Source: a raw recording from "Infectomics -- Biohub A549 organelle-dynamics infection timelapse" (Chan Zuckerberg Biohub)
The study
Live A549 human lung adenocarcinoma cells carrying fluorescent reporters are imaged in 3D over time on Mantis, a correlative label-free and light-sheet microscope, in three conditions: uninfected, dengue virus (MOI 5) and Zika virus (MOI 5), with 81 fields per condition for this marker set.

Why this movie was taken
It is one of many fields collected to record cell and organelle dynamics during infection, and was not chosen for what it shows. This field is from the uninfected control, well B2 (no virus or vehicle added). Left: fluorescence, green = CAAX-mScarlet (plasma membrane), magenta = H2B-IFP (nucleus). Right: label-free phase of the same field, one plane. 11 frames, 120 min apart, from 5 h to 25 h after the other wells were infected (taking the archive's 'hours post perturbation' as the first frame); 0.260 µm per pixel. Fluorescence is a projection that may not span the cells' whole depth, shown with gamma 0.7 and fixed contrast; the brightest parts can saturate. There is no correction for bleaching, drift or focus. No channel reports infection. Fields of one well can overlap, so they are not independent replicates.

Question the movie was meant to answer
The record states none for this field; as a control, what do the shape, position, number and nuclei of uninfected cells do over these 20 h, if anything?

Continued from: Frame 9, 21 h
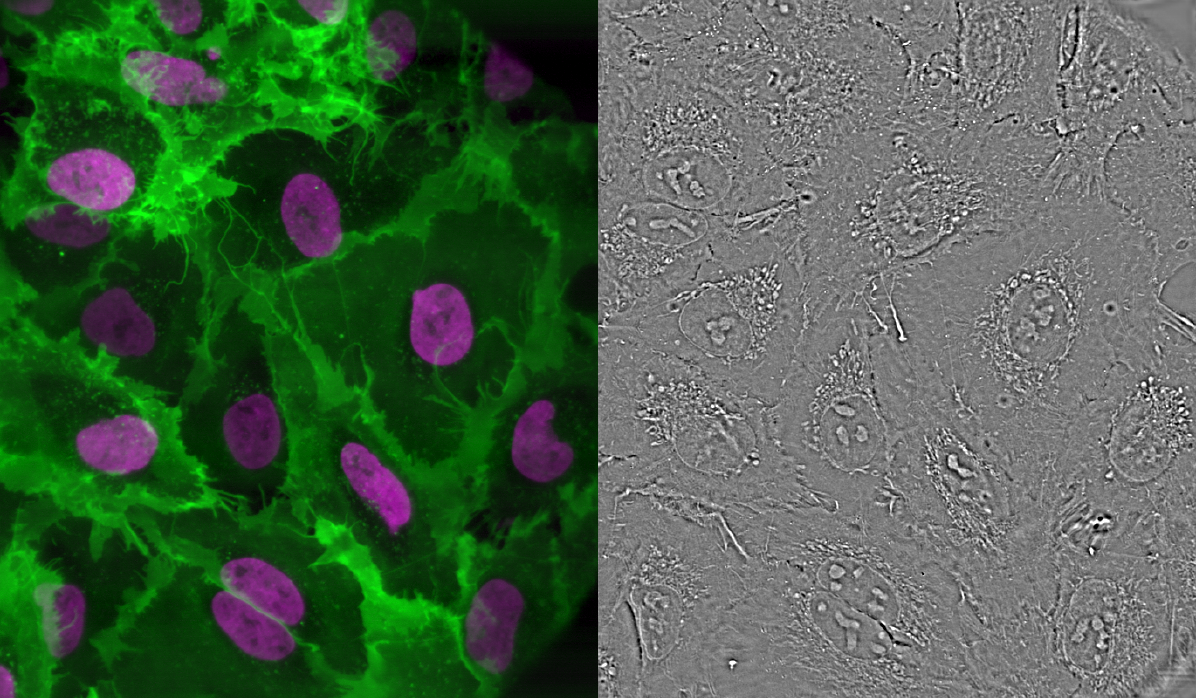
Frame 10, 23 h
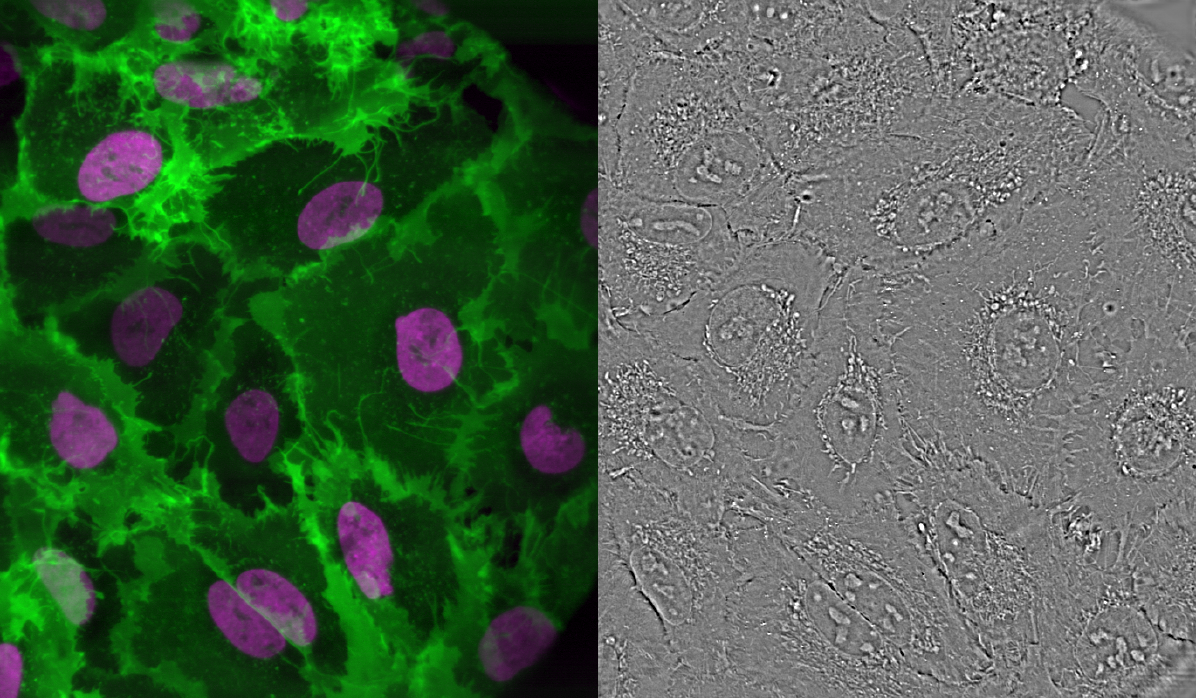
The central cell has finished pulling up its rear. Its long tail is gone and a comb of short spikes now marks its upper margin, while its nucleus has moved about 17 µm farther down and broadened, with a small bulge again at the end that carried the bud. Most of the long CAAX threads that ran from it to the small cell are no longer visible, so those tethers probably detached or retracted. The broad right-hand neighbour has a smooth, rounded lobe where they ran.

That neighbour also lies farther over the upper-middle cell's nucleus, which has swung from upright to slanted, with its granules drawn out along the same axis. The cell is probably repolarising as its cytoskeleton reorganises, perhaps in response to crowding.

The small cell has moved off the nucleus below, ending its second overlap. The paired nuclei have turned slightly together, and the CAAX border between them still continues past their upper-left end, as expected of two cells. The separate H2B speck at the top is no longer distinct, so its micronucleus reading stays unconfirmed. All clearly visible nuclei remain in interphase.

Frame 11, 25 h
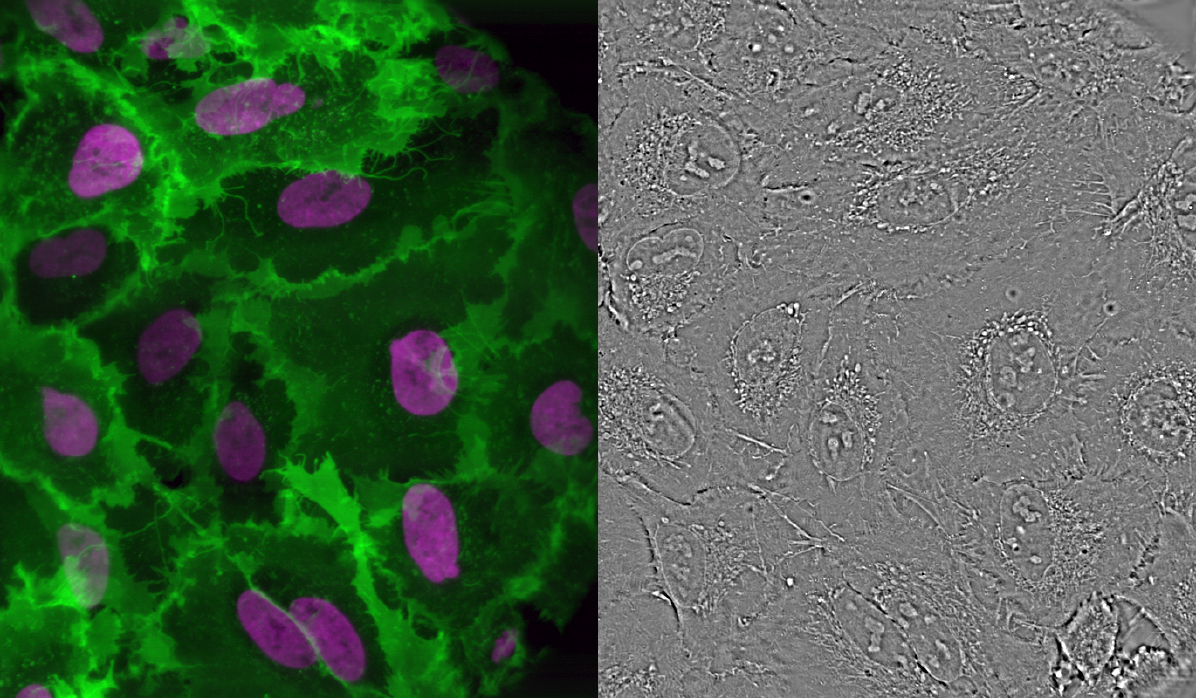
Another cell, at the lower right, has probably entered mitosis. Its broad interphase nucleus has been replaced by a small, narrow H2B body, and phase shows a compact, high-contrast cell with ground opened around it. A metaphase plate seen edge-on would fit, but so would apoptotic condensation. As the last frame, this cannot be settled by respreading.

The upper-middle cell's nucleus has swung nearly crosswise and no longer lies under its right-hand neighbour's margin, so that overlap was also temporary. The small cell has lost most of its bright ruffled tuft, probably as protrusion eased and it spread. At the top, a faint H2B speck again lies beside the lobed nucleus, which favours a micronucleus once more.

The paired nuclei have slid apart into a V, and the CAAX line between them runs on past their upper end, as expected of two cells sliding along a shared border. The central cell, recognised by the bulge still at one end of its nucleus, has shifted that nucleus about 18 µm away from them, while a bright, spiky-ended sheet fans out on the side it left: a trailing margin or a fresh protrusion. Unaided, these cells keep moving, overlapping and probably dividing.

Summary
These uninfected A549 cells turn over contacts, crawl and divide while their loose sheet closes. Cells spread protrusions, contract and draw up their rears, leaving CAAX-lined retraction fibres. At 5 h wide ground was open; by 19 h cells covered almost all of it.

Five cells rounded up with condensed H2B: one at the right edge at 5 h, the central cell at 7 h, the left-edge cell at 13 h, one at the upper right at 17 h and one at the lower right at 25 h. The left-edge cell gave the strongest case for division: two condensed H2B bodies at 13 h, then two decondensed nuclei in flattened cells at 15 h. The central cell had respread by 9 h, but only one nucleus of its brightness could be found.

The small, membrane-bright cell released its tensed arms by 9 h, crept over its upper-left neighbour by 11 h and withdrew by 17 h, as that neighbour also moved off. It overlapped another cell, a daughter of the left-edge division, around 19 h and left by 23 h. The central cell crept upward until 13 h, then moved down; it threw out a short-lived upper lamella at 17 h, retracted it and travelled toward the lower right through 25 h. Nuclei turned, indented and recovered as cells moved.

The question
The movie answers this partly. Shape and position change clearly: the small cell changes from concave arms (5 h) to a broad body (11 and 15 h), its nucleus moving roughly 67 µm net by 25 h, and the central nucleus moves about 25 µm between 17 and 19 h alone. More nuclei occupy the field at the end, but cells cross its edges, so this is not a measured division rate. The 13 and 15 h frames support one completed division best; the events at 5, 7, 17 and 25 h are probable mitoses whose products were not identified with confidence. Most nuclei stay in interphase, yet bend, bud and rotate without virus. I saw no confirmed death. One field sampled every 2 h cannot give rates, continuous identities or a comparison with infection.

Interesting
1. Cells repeatedly overlap for hours, then part (small cell, 11–23 h). This could mean weak contact inhibition of locomotion. Overlap is fairly certain, its cause is not. Full z-stacks every few minutes, with sparse two-colour membrane labels and E-cadherin perturbation, would test it.

2. Two nuclei in neighbouring cells, apart at 5 h, dock across their shared border by 15 h, flatten into halves of an oval, turn together and slide into a V by 25 h. They can be followed as two cells, with CAAX signal between them throughout, so one binucleate cell is unlikely. Another field of the same well shows a similar pair. Whether junctions pull the nuclei to the border or crowding pushes them there is unknown; junction and actin imaging with disruption of nucleus–cytoskeleton links would test it.

3. Indentations resolve within hours, but the central nucleus carried a terminal bud from 9 h, just after the cell had rounded up, to 19 h, with a tip or bulge at the same end through 25 h. The bud could mark local lamina weakness or a chromatin bridge remnant; in HeLa cells buds arise from bridges or during interphase [PMC2851613]. With no sister nucleus found, a flawed or failed division is possible. I am confident of the shape, not the cause. Lamin A/C and B1 imaging, tracking from mitosis and actomyosin inhibition would separate these.

